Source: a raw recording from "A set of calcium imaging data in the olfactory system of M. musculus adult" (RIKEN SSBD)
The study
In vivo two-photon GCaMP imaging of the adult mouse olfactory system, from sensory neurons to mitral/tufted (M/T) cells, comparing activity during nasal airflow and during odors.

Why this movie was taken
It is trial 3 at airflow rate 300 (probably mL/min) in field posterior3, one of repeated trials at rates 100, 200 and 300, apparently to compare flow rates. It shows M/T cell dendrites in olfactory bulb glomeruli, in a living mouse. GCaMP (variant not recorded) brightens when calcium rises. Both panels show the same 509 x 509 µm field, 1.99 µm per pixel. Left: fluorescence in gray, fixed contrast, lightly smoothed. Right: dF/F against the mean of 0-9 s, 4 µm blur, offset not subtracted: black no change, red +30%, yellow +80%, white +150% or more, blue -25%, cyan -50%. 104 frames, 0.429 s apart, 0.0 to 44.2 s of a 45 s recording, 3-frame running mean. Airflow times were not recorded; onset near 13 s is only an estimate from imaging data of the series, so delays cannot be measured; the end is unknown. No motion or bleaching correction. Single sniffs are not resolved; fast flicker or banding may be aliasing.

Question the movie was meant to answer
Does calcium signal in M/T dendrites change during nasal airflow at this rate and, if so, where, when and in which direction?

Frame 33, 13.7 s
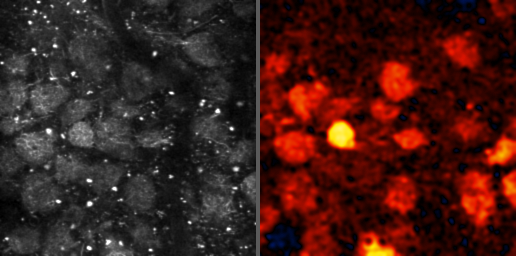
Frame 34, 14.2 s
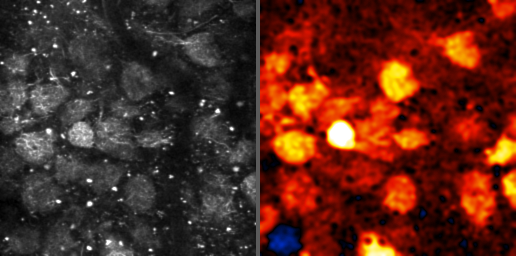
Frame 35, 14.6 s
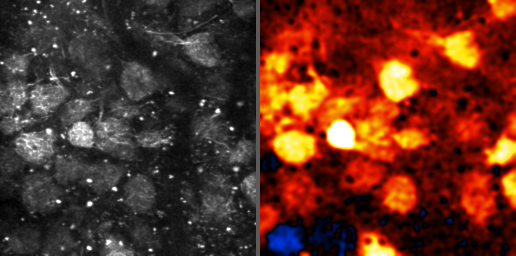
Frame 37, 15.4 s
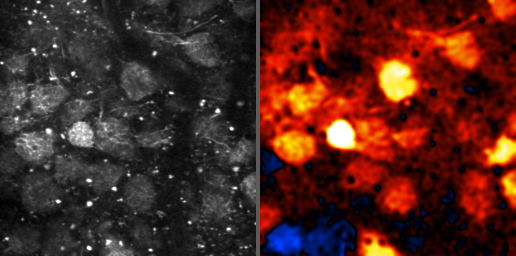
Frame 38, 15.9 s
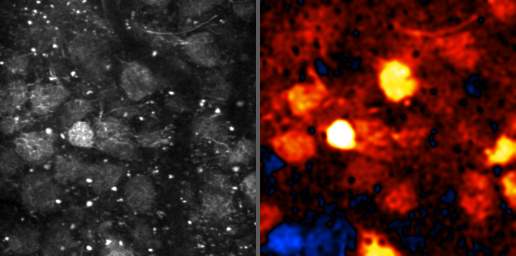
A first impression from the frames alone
Calcium sinks to a flat floor during flow, then overshoots for many seconds. Frames: this glomerulus swings by about 7-8% at rest, falls to about -21% by 15 s and stays almost constant to about 24 s. It recovers by 27.5 s and holds near +15-20% for much of 28-39 s. Its resting swings disappear on the floor, as if ongoing activity were silenced, so the floor may be the quiescent fluorescence of these tufts. The long overshoot exceeds its resting swings. Inference: tonic inhibition, or loss of tonic sensory drive, followed by rebound or renewed input. Known from other work cited in my notes: suppressed M/T calcium usually accompanies suppressed glutamate input.

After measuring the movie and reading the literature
Airflow quiets one smell-relay cluster, then it overshoots
In one living mouse, blowing air through the nose made the calcium signal of one cluster of smell-relay dendrites fall and stay almost flat in all six trials examined, and afterwards it rose above its resting average for roughly ten seconds.

What cannot be settled comes first. There is no spike recording, drug, no-flow control or true zero, so silence and its cause are inferences. All counts concern one glomerulus in one field, in four trials at rate 300 and one each at 200 and 100.

A glomerulus in the lower-left corner has lively resting calcium. When air begins to flow, while many neighbours brighten, it dims within about 2 s and stays level for about 9 s. After gamma correction the drop is 30% with SD 0.5%, against swings of -10 to +13% at rest; the movie's own scale agrees with the reader's -21%. The fall (29-36%), the loss of fluctuation (flow/rest SD ratio 0.05-0.13) and a positive mean at 28-39 s recur in 6 of 6 trials. Ten other regions in the same six movies give 60 such ratios: none reaches 0.13, though seven are below 0.5.

Artefacts do not explain this. Drift is about one micrometre and does not reverse, the dimmed image is a scaled copy of the resting one, three other ROI choices agree, and frames spaced beyond the running mean show the same loss. The averaging could still hide sniff-locked activity.

Whether this is a fixed floor is less certain. Raw levels agree within a CV of 2.1%, and rest never reaches them. But the resting means are themselves imprecise, the rate-100 level is the highest of six, and after subtracting the adjacent gap the levels spread by about 8%, no tighter than rest. The first reader's refutation by deeper suppression at stronger flow is not met, but neither is a constant level proved.

The overshoot peaks above the highest resting value in 6 of 6 trials, yet is above it for only 60-96% of 28-39 s at rate 300, 28% at 200 and 12% at 100. Nor is the behaviour unique: a left-edge glomerulus shows a weaker fall and a rise afterwards in all six.

Best reading: tonic M/T activity is strongly suppressed, probably near silence. Lateral inhibition, reduced excitatory drive, rebound and renewed input are not separated.

The kind is known. Odor-inhibited juxtaglomerular neurons show calcium falls, firing reduced or blocked, and rebound in 4 of 7 cells (PMC3578271). Clean-air inhalation can phasically suppress M/T cells (PMC6597857). Suppressed tuft responses with odor need ionotropic glutamate transmission (PMC8578712). The likely source paper could not be read and may plot such glomeruli. Left as new is sustained suppression by airflow with near-noise fluctuation, then a raised period.

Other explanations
1. Focus or lateral motion: very unlikely (<3%). Drift about 0.65 px, monotonic, not reversed on recovery. The floor image is a scaled copy of rest (slope 0.58-0.64, r 0.97 in the four rate-300 trials). Core, upper and lower ROIs agree. Nearby puncta not fully saturated fall mostly 5-8%, one 14% lying in the suppressed neighbour, two rise 10-15%.

2. Detector offset, clipping or display: rejected (<2%). The level is about 26 of 255 linear units, the dark gap under 1. Gamma and black level change only the percentage.

3. Running mean or spatial smoothing: cannot create the flatness, since rest passes the same filter and non-overlapping frames agree. They do lower all SDs and hide fast activity, including sniff-locked activity.

4. Bleaching, blood or optical spillover: cannot be the main cause (<5%), as signal later exceeds baseline. But the gap beside it falls about 16%, so part of the level is shared background; subtracting it weakens the constancy of the floor.

5. Aliased breathing: not a cause of the mean drop. It could contribute to the resting swings and their loss; untested.

6. GCaMP insensitivity at low calcium, with weak firing left: open, about 25%.

7. Graded suppression that happens to look alike across rates: open, about 35%, since only one trial at 100 and one at 200 were measured, and an excited glomerulus was equally driven at 200 and 300 (192% against 193-209%) and weaker only at 100 (89%).

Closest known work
PMC3578271 (opened), nearest. Mouse juxtaglomerular neurons: INHIBITED responses are calcium falls in continuously active cells, with loose-patch proof of reduced or blocked firing (median -88%, n = 7) and rebound above prestimulus rate in 4 of 7; 11% of responding glomerular regions INHIBITED. Same: silencing of ongoing activity, calcium drop, rebound. Left as new: airflow instead of odor, M/T tufts, the measured loss of fluctuation on a flat level in 6 of 6 trials, and a raised period of about ten seconds.

PMC8578712 (opened): suppressive MT tuft GCaMP6f responses, presumed inhibition of ongoing spiking, abolished by APV+NBQX, not by GABA-B block. Differs: odor; no floor or overshoot in the passages read.

PMC8059884 (opened): suppressive MT calcium nearly always with suppressed glutamate. Differs: odor.

PMC6597857 (opened): phasic suppression in MTCs with clean-air inhalation (21 of 231 sTCs, 2 of 89 MCs). So suppression by clean air is itself known. Differs: phasic, not sustained.

PMC3027679 (opened): rat, deodorized flow; cites earlier work that continuous airflow makes mitral cells fire continuously, the opposite direction.

PMC12506969 (opened): airflow and calcium in bulb inhibitory interneurons; a possible source of inhibition.

PMC11908152 (opened): exclusively suppressed MTC glomeruli with odor.

Wu 2017 (PMC6596515), on airflow patterns in the bulb, was not available.

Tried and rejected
Focus shift, drift, clipping, bleaching and running-mean overlap were tested and rejected as causes.

Uniqueness to one glomerulus, rejected in part: a left-edge glomerulus (x 4-18, y 155-170) falls 9-12% and is 15-23% up afterwards in 6 of 6 movies, with SD ratio 0.26-0.77, so a weaker fall without the near-noise floor. Neighbour N rises briefly at onset, then falls 13-16% in 5 of 5 trials at 200-300, without overshoot at rate 300; its fluctuation is also reduced there (ratio 0.22-0.54).

A strictly rate-independent floor was my first reading; gap subtraction and the error of the resting mean weakened it to a possibility.

Shared fluctuation: at rest r with the field mean is 0.06, -0.18, -0.01, 0.23 in the four rate-300 trials; on the floor up to 0.50, consistent with out-of-focus light.

Onset latency was not used: three-frame averaging, no stimulus trace.

